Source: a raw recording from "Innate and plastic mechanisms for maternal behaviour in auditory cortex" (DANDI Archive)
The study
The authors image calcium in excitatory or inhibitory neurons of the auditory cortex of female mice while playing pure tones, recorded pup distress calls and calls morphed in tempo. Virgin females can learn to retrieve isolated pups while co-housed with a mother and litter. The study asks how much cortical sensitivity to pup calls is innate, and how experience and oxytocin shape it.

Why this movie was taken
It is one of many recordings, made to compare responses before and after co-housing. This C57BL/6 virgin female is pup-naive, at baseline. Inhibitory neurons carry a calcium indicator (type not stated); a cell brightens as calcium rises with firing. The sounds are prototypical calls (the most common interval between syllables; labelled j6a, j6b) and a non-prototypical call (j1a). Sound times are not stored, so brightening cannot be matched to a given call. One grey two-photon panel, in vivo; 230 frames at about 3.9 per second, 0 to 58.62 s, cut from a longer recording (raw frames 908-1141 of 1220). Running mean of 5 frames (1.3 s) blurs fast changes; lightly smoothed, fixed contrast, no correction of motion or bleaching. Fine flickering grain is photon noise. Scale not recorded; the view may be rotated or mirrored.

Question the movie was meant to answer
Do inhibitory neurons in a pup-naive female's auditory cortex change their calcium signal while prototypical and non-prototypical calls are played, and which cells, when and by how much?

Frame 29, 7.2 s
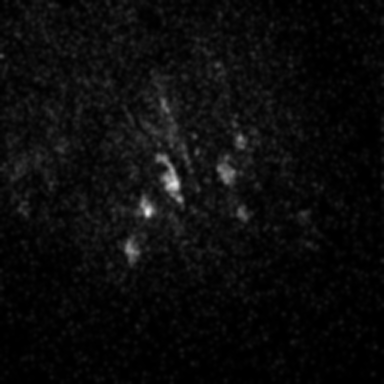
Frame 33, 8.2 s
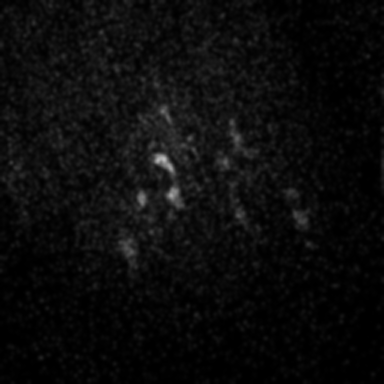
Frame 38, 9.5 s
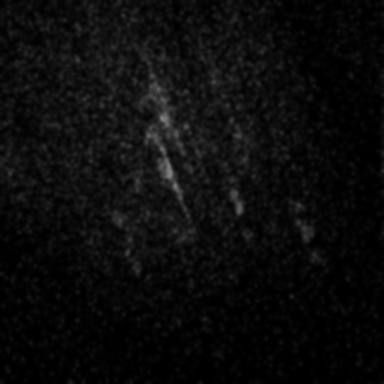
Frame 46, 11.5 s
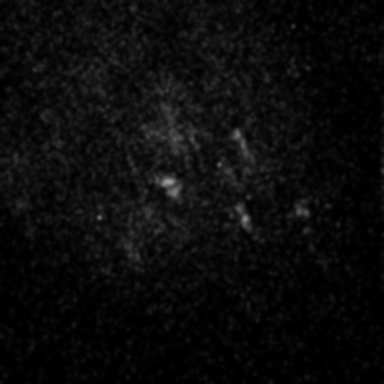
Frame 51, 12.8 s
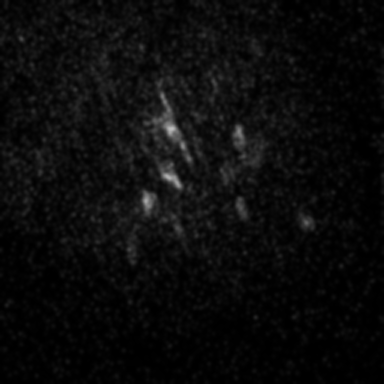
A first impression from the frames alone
Each strong brightening of the neighbour interneuron comes close to a sign of brain displacement. Frames: the neighbour is bright at about 5.6-6.7 s, 14.3 s, 26.4-28.9 s, 41 s and 55 s. Two of these follow the movement bouts. At 6.7 s the small spot is already drawn out along the later smear axis and a faint patch lies near the place of the outlying soma. The 41 s rise follows the jolt at 38.4 s. At 55.0 s the spot looks lengthened and the outlying soma returns. The last event, which the notes treat as the strongest calcium candidate, therefore may not be free of displacement. Inference: either this interneuron is recruited by movement or arousal, or small displacements carry its core and dendrites into focus. At 11.5 s and 18.9 s the outlying soma is visible while the neighbour is not bright, so the two can dissociate, though those frames are distorted. Spot lengthening at 4.9 s, when the first rise begins, is unclear.

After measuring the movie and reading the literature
A flashing brain cell: movement link not established
One inhibitory neuron in a mouse's hearing cortex brightens five times, each time within 1.5 seconds of a sign of brain movement, but that closeness could be chance, and in at least two of the five the surrounding picture is undisturbed at the peak, so a focus change alone is unlikely there.

The tests that would settle this cannot be run here: a calcium-independent channel, a depth stack, unaveraged frames, sound times and video of the animal are all missing. The statistical test of the link could be run and is mostly against it.

One inhibitory neuron brightens five times, and 5 of 5 rises lie within 1.5 s of a sign of displacement. But displacement fills 32% of frames; sliding one record past the other gives p from 0.02 to 0.68 depending on the window. After 29 s, 2 of 2 rises are near a jolt, p 0.12; counting a smaller hump at 44-45 s with no elongation near, 2 of 3, p 0.16. Closeness is seen; association is not established. Measurements for a link also exist: brightness correlates with a signed common shift after 29 s (r -0.37, p 0.00), though not with the size of the shift (p 0.22) or spot length (p 0.62).

Focus alone is unlikely for at least 2 of 5 rises. At rises 2 and 4 the rest of the field matches dim frames as well as dim frames match each other (0.794 and 0.785 against 0.782) and the spot is round at the peak. The soma keeps its width while its peak is 2.6-4.4 times the dim level, and dendrites brighten too. In the 38.4 s jolt the cell is dim and brightens about a second later. Rise 1 matches too but carries a growing shift, rise 3 starts in smeared frames, and rise 5 matches worse (0.752) and shows elongation and shift, so focus may help there. Shifts of 1-2 px hardly alter the match; small axial moves remain possible throughout.

Averaging five frames (1.3 s) blurs timing by about half a second each way, so the 0.5 s lead in rise 5 is weak, and the lead in rise 1 vanishes at a lower threshold. Averaging cannot create a rise lasting several seconds. The excerpt supplies only five rises from 59 s of a recording of about 313 s, so chance proximity is plausible. A single optical plane is the reason focus cannot be excluded.

The outlying soma rises with the neighbour in 4 of 4 testable rises, R1 and R2 in 3 of 4 each; the outlier is also bright in bouts when the neighbour is dark. What drives the cell is untested.

The cell is absent from, or not identifiable in, five other movies. The source paper could not be opened. The nearest paper opened shows z-motion confounding interneuron calcium. What remains new is one cell in one movie.

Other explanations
1. Focus alone makes all rises: about 10%. For: bouts change the field; rise 5 field dip, elongation and O; signed shift r -0.37; small moves undetectable. Against: rises 2 and 4; N dim in the 38.4 s jolt and bright 1 s later with a round spot; unchanged width. Focus contributing to rises 3 and 5: about 50%.
2. Movement or arousal recruits the cell: about 35%. For: 5 of 5 within 1.5 s. Against: shift tests mostly not significant, 2-of-2 late p 0.12, order differs between events, no behaviour record.
3. Sound response, with or without startle: about 40%; untestable, sound times not stored.
4. O as a displacement sign: doubtful. O rises with N in 4 of 4 testable rises (4-31, 31-53, 7-16, 17-54) and stays at 51 after 55.8 s, but is 8 in the 38.4 s jolt. It is also bright in bouts when N is dark, so a displacement part remains. R1 rises in 3 of 4 (147-136 in rise 1), and R2 in 3 of 4 (not rise 5), so no fixed co-active group is shown.

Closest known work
Nearest: PMC7318612 (opened): in running mice z-motion alters VIP bouton calcium signals and their correlation with speed; somata said to change relatively little for a few microns. Same: motion against calcium in interneurons. Differs: visual cortex, boutons, z marker.
PMC10216262 (opened): auditory cortex SOM and non-SOM cells go up or down at arousal transitions. Differs: behaviour measured.
PMC8058405 (opened): running raises spontaneous firing, more in narrow-spiking cells; electrophysiology.
PMC6751373 (opened): movement effects heterogeneous in auditory cortex units.
PMC8387235 (opened): same field, photometry and tetrodes; passages read have no such event.
Left as new: only this one cell's five rises in one movie; no new principle.

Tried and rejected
Dropped after rechecking: that N leads displacement by about 1 s (threshold-dependent in rise 1; 0.5 s in rise 5), that N, R1 and O form a fixed co-active set, and declines of 0.72 and 1.42 s. Dissimilarity, anisotropy and template correlation against N: none significant after 29 s. Field-change correlations in other movies are not a motion trace and are not used. Width at 2-3 s: peak finder left the cell. Central soma is near the display ceiling, not interpreted. Not possible here: unaveraged frames, other channel, depth stack, animal video, sound times.

